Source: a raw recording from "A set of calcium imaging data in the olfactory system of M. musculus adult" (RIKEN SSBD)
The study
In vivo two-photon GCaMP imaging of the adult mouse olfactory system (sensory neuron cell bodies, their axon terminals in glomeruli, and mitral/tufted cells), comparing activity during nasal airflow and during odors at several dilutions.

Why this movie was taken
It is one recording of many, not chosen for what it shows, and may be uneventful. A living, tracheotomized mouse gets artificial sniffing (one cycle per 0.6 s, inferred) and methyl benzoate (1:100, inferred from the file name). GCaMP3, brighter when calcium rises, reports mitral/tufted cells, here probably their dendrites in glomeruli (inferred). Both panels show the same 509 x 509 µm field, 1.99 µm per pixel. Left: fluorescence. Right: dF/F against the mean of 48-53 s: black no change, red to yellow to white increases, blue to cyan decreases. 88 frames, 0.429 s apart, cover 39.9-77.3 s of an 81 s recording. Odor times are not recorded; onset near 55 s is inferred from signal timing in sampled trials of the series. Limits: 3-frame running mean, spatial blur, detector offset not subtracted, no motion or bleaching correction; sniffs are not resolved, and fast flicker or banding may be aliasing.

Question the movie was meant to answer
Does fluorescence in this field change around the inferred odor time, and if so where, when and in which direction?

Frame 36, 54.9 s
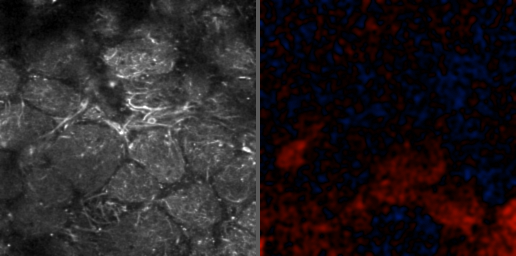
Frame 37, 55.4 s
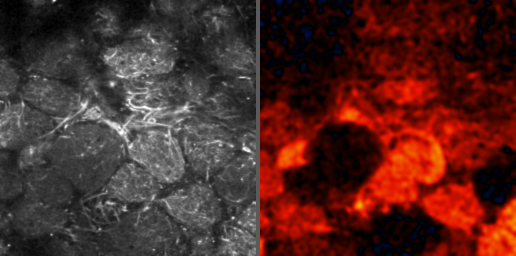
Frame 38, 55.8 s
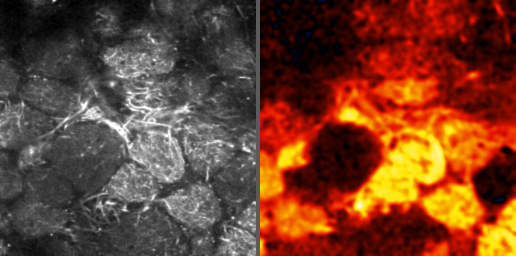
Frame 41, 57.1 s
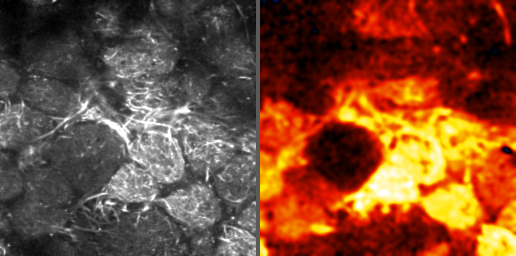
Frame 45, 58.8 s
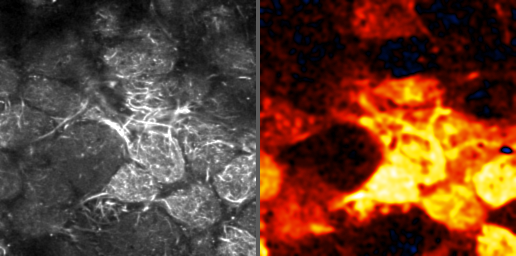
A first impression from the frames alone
One glomerulus responds at odor onset, fades during the odor, then responds again more strongly after the probable offset and stays raised about 10 s. Seen: the tufts gain calcium with the first responders and fade by about a third soon after 56.2 s. They hold about 16% when other glomeruli collapse at 67.4-67.8 s, then climb to about 43% by 69.6 s and are still about 25% at 77.3 s. The rise fills one glomerular outline and also shows in raw fluorescence. Per the summary, two other recordings of this field repeat it. Established: slow calcium clearance cannot create a new rise. Inference: candidates are receptors already saturated or shunted during odor and driven again as concentration falls, rebound from interneuron inhibition, or a network state that outlasts the stimulus. If receptors saturate, the tufts should be driven best by an intermediate concentration passed twice, on the way up and on the way down; an early fade followed by an off-peak fits that, and the study's dilution series can test it.

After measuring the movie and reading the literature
One smell unit fires again after odor
In all three recordings of one patch of a mouse's smell center, the output-cell branches in one unit respond when the odor probably starts, fade, and then respond again for at least 7 seconds, just as most neighboring units switch off.

What is missing comes first. No blank-air trial, other dilution, other odor duration, concentration record or sensory-terminal recording is available, and odor times are inferred. The cause is therefore untested; what follows is one field, in three recordings.

In 3 of 3 recordings, the mitral/tufted tufts of the lower-left glomerulus respond twice. In the main movie they peak at 56.2 s (60% dF/F) and sink to 19% late in the odor. When other glomeruli collapse at 67.4-67.8 s they pause at 14%, climb to 40% at 70.4 s, and are still at 22% when the movie ends.

The second rise is not an artefact. It is 22-26 baseline standard deviations, involves at least 99.6% of core pixels, spares the surrounding ring (3-8%), appears in the gray panel, and comes with no more than 0.3 pixel of shift. The 3-frame mean blurs timing but cannot build a trough and a new rise; the excerpt does hide the return to baseline.

Three parts of the first reading fail. The second response is weaker than the onset peak in 3 of 3 (40 vs 60, 37 vs 67, 30 vs 75%). The fade is two thirds. And it is not alone: of 16 hand-placed regions, 3 have a second peak above 10% in every movie. Among the 12 with a strong onset response, 2 do: this one and, more weakly, the triangular one (13-17%). The upper-left region is almost purely OFF.

ON and OFF light largely the same fine structure (correlation 0.72-0.83, against 0.88-0.92 for repeats of one phase), except for an ON-only fibre at the edge.

Slow calcium clearance cannot make a new rise (established), so excitation must return. An intermediate-concentration preference (about 40%) fits the early fade and delayed return, and mitral/tufted glomeruli that rise then fall with concentration exist (PMC11908152). Release from inhibition (about 35%) fits nearly as well (PMC3578271). A glomerulus-selective airflow cue or second stimulus (about 20%) is not excluded.

Against the concentration idea: adaptation alone explains the fade, and a washout order is resolved only for upper-left before lower-left (3 of 3, 1.8-2.2 s). Triangular vs lower-left differs by 0.8, 0 and 0.9 s, inside the averaging window. The growing OFF and shrinking ON peak across files 4 to 6 is limited to this glomerulus; upper-left OFF shrinks.

OFF responses are known. The nearest paper I opened, PMC3578271, found them in 2% of 91 responding glomerular regions; see also PMC4219419 and PMC6397952. What remains is a dual, long-lasting ON-OFF example in mitral/tufted tufts. The source paper could not be read, and its figure S4 may show it.

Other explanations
1. Release from inhibition or rebound when neighbors stop (about 35%). For: it begins as strongly active neighbors fall; rebound above baseline was seen in 4 of 7 odor-inhibited juxtaglomerular neurons (PMC3578271). Against, weakly: this glomerulus stays above baseline during odor (19-23%) and the second rise lasts at least 7 s.
2. Second stimulus: valve or airflow change, or residual odor (about 20%). For: no valve or flow record, and the study itself concerns airflow responses. Against: 10 of 12 onset-responsive regions show no second peak, so the cue would have to be glomerulus-selective. Residual odor detected by a sensitive glomerulus overlaps the leading idea.
3. Sniff bursts at offset, a known cause in awake mice (PMC3610170): under 3% if the inferred artificial sniffing is right.
4. Different dendrites carrying ON and OFF: mostly not. Fine patterns correlate 0.72-0.83 between phases, but 0.88-0.92 between repeats of one phase, so they are not identical. One fibre at the lower-right edge is ON-only in 3 of 3 and may be passing through.
5. Motion, focus, spill-over, display or averaging artefact: under 3%. The field is a single optical plane, not a projection. A 3-frame running mean (1.3 s) rounds and delays peaks but cannot create a trough and a 3 s rise. The dF/F baseline (48-53 s) only scales it, and the gray panel, which has no such baseline, shows it too. Excerpting hides the return to baseline. Sniff aliasing could ripple but not make a smooth rise in the same place in 3 of 3.

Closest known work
PMC3578271 (opened), the nearest: two-photon calcium imaging in mouse; OFF responses in juxtaglomerular neurons follow odor duration; 2% of 91 responding glomerular regions were OFF; rebound after inhibition. Same: calcium rise after odor offset in a glomerular region. Differs: synthetic dye, mainly interneuron-type cells, responses sorted as ON, OFF or INHIBITED; no dual ON-OFF glomerulus in the passages I read.
PMC4219419 (opened): mitral cells occasionally show off-responses in long odor trials, citing earlier work. Differs: cell bodies.
PMC6397952 (opened): a subset of mitral/tufted cells responds to concentration decrements. Differs: spikes, single-sniff scale.
PMC11908152 (opened): mitral/tufted glomeruli whose response first increases then decreases with concentration, not by rapid adaptation. Supports the intermediate-optimum premise; a search for offset terms found nothing.
PMC8059884 (opened): glutamate signals onto mitral/tufted dendrites vary in time course, including slow return after offset.
PMC3610170 (opened): apparent offset responses from sniff bursts.
PMC5890244 and PMC8127944 (opened): passages read gave nothing on OFF responses.
PMC4585128 (abstract only): habituation after 30 s odor.
Left as new, at most: one mitral/tufted glomerulus with both a strong ON and a long OFF phase, 1 field, 3 of 3 recordings.

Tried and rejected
My first colour decoding clipped values near 30% and was replaced. Rejected as sole cause: drift, spill-over, saturation, clearly different dendrites for ON and OFF. Pixels chosen as ON- or OFF-preferring in movies 4 and 5 differed only mildly in the main movie (ON 1.17 vs 0.93, OFF 0.83 vs 0.95). Withdrawn after the 16-region count: a reproducible three-glomerulus order; 'every core pixel rises' (99.6% in movie 4); a field-wide growth of OFF responses with repetition. Regions were placed by hand, not an exhaustive segmentation. Ten paper searches were used; the presumed source was not found.

